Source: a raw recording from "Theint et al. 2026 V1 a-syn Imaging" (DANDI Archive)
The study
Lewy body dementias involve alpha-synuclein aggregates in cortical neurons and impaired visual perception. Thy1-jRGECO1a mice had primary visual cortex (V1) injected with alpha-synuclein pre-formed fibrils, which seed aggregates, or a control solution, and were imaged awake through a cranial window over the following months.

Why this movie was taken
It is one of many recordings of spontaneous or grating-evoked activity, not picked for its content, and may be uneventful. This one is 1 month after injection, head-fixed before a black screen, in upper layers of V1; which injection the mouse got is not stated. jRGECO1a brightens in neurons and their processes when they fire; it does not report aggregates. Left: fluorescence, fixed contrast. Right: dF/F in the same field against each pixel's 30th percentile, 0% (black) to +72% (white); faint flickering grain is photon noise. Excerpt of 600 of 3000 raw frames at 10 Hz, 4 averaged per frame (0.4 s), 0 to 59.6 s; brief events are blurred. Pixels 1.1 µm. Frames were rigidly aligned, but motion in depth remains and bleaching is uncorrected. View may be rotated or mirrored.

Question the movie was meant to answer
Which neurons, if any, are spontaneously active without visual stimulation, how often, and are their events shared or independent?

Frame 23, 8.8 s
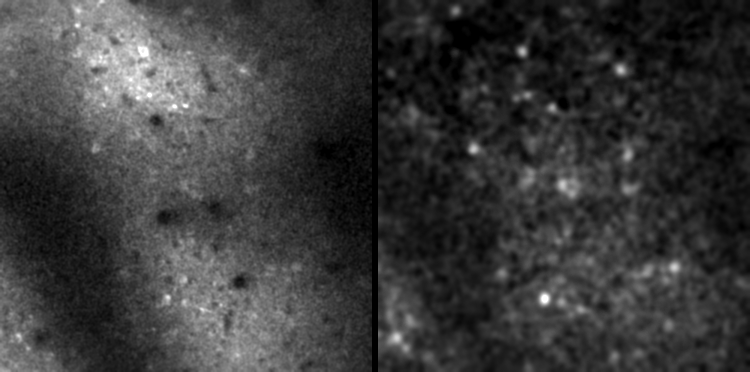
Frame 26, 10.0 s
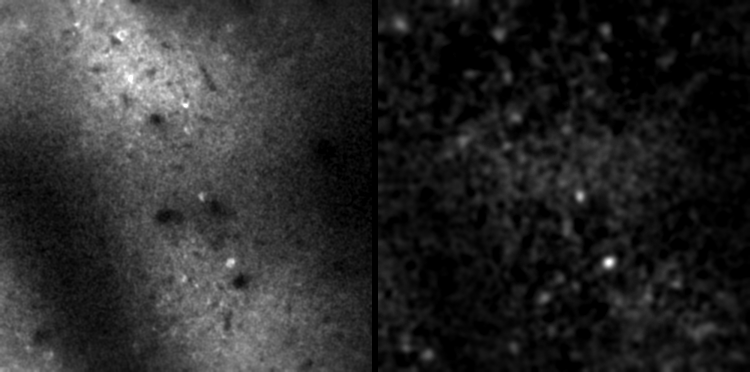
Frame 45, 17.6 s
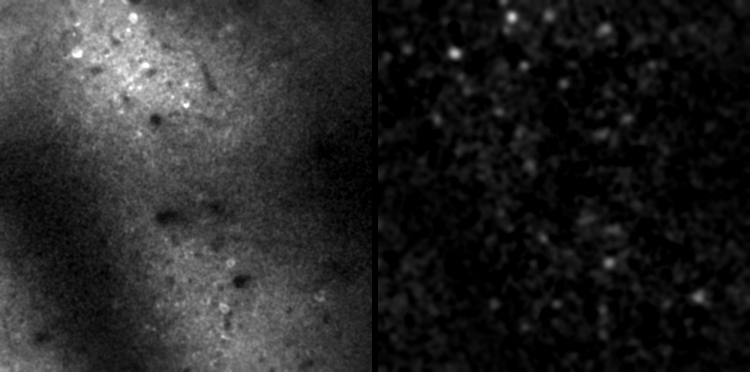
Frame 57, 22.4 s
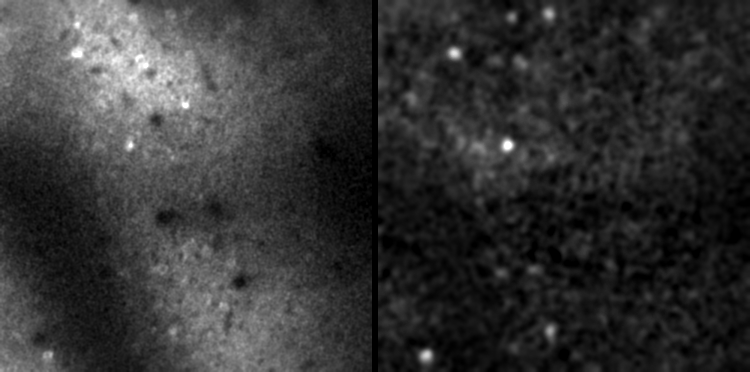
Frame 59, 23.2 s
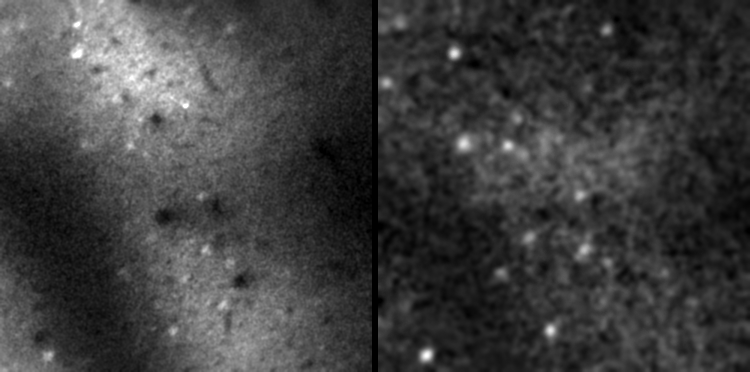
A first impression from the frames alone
A built-in depth marker separates neuropil surges from depth shifts. When this bright soma leaves focus it becomes a dark hole beside a bright spot in dF/F. The hole is visible at 8.8 and 31.2 s, still hinted at 32.0 s and less clearly at 32.4 s, and mild at 23.6 and 34.0 s. Neuropil is already low at 32.0 to 32.4 s while the marker and the texture remain displaced. At 35.6 s neuropil is high with no clear hole. Displacement therefore seems neither sufficient nor necessary for raised neuropil, which favours a real neural or arousal component. This goes further than the summary, which left the two confounded.

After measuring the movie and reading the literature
Background glow surges are not simple refocusing
In one minute of recording from a mouse's visual cortex, the tissue once stayed displaced for over two seconds while the background glow, raised at the start, fell to only slightly above normal, so lasting displacement alone does not make the big glow surges, but whether those surges are nerve activity or brief movement could not be settled.

When an awake mouse stirs, its brain moves under the microscope and its cortex changes state. Both can brighten the haze of fine nerve fibres between cells. The first reader proposed that one bright cell, which becomes a dark hole beside a bright spot when tissue shifts, can tell them apart. The decisive tests (a depth stack, unaveraged frames, pupil, running, an inert dye) could not be run.

One half of the claim holds, on one event. A displacement estimate from static texture, excluding the marker, agreed between two halves of the field (r=0.92). It shows one sustained excursion, 31.2-33.6 s. Neuropil was 11% above baseline in its first frame, then averaged 4.2% over six frames while still displaced, close to the clip median of 3%. It was still about 2 points above neighbouring frames, so displacement adds a little. Lasting displacement is thus not sufficient for a large surge (1 of 1).

The other half, that displacement is not necessary, is weaker. At 35.6 s neuropil reached 13% with ordinary displacement (45th percentile) and no hole. This is one of four surges, and the axis cannot see shifts in other directions. A direction-free test placed that frame at the 7th percentile of texture match, although a later frame matched as poorly with low neuropil. The cell itself is a weak gauge, rank correlation -0.31 with texture displacement.

Movement is not removed from the picture. All three sharpest texture losses come one frame before the three largest peaks, a post hoc pairing that 0.4 s averaging could influence. Five of eight peaks above 7% have no such loss. Surge frames also carry larger row-to-row brightness steps (p=0.007), which may reflect fast movement or a real spatial pattern. A field-wide 11% fall at 12.8-13.2 s without displacement shows that uniform changes of unknown cause occur.

I favour neuropil calcium accompanying movement or arousal (about 55%), with transient motion (25%) and optical or blood-volume change (15%) open. The arousal link is untested. A roughly uniform 11-22% rise survives removal of the displacement pattern.

None of five other movies repeats the contrast; in two of six, both with gratings, texture state predicts neuropil beyond chance.

The source paper could not be opened. Ryan and colleagues already tracked depth frame by frame in mouse V1 and showed paired dimming and brightening during running; coherent neuropil is established. What remains is a quality check on one recording, not a finding about cortex or alpha-synuclein.

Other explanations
1. Lasting change of imaging plane along the plateau's direction explains the surges. Against: frames 80-85, R2 0.03, uniform residual. For: maps at 23 and 79 match the plateau map (r 0.71, 0.80), and the plateau is 2.2 points above its neighbours. About 5% as whole cause; a likely partial contributor at 8.8 and 31.2 s.
2. Transient motion, or displacement in a direction the z axis cannot see. For: texture drops one frame before 3 peaks; row-step enrichment; frame 90 at the 7th percentile of direction-free match. Against: frame 92 matches as poorly with neuropil 2.1%, frame 89 worst of all with 4.0%, frame 24 matches well with 18.6%. About 25%.
3. Uniform gain, blood-volume or window-optics change. For: near field-wide rises and the -11% dip; dark areas also change. Against: rises spatially uneven; no consistent vessel-area change, but that test is too coarse to exclude it (SD 11-12 px). About 15%.
4. Neuropil activity unrelated to movement: not separable from the leading account with three post hoc events.

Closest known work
Nearest: PMC7318612 (Ryan et al. 2020; opened, passages): frame-by-frame z-displacement in awake mouse V1 from an anatomical marker and reference stack; running dims one structure and brightens another, and correction changes the apparent activity-running correlation. Same: paired dimming and brightening as depth cue, separating depth from activity. Differs: vessel marker with reference volume, synaptic boutons. Left as new here: only one instance, in this recording, of sustained displacement outlasting a neuropil surge.
PMC5519560 (opened, passages): V1 neuropil fluctuations coherent over at least 200 µm, movement frames excluded. Differs: no depth test.
PMC10238096 (opened, passages): movement-linked cholinergic and noradrenergic axon signals checked against mCherry and autofluorescent blebs. Differs: axonal, second channel.
PMC9518861 (search opening only): two-channel motion correction. PMC5105162 (search opening only): pupil-linked adrenergic and cholinergic activity in cortex.

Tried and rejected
Soma/local ratio as sole depth gauge (too variable). Overall texture match against neuropil (rho 0.12, p 0.16) and lagged correlations in this movie (all p>=0.08): the link rests only on extreme drops. Direction-free texture test: only weakly sensitive to the known plateau, and it fails to certify frame 90 as unshifted. In-plane residual shift within 0.4 px. Vessel-area test inconclusive. Post-surge dip clear only in the main movie. Processing: 4-frame averaging can blend movement and brightness within 0.4 s, so it could create the one-frame order of drop and peak; rigid alignment leaves axial motion and within-frame shear; the dF/F hole depends on the 30th-percentile baseline, but the left panel shows the same change; the 60 s excerpt holds only one sustained displacement. None of these readily produces frames 80-85, displaced with low neuropil. Raw shifts, 10 Hz frames, z-stack, pupil and running were unavailable.

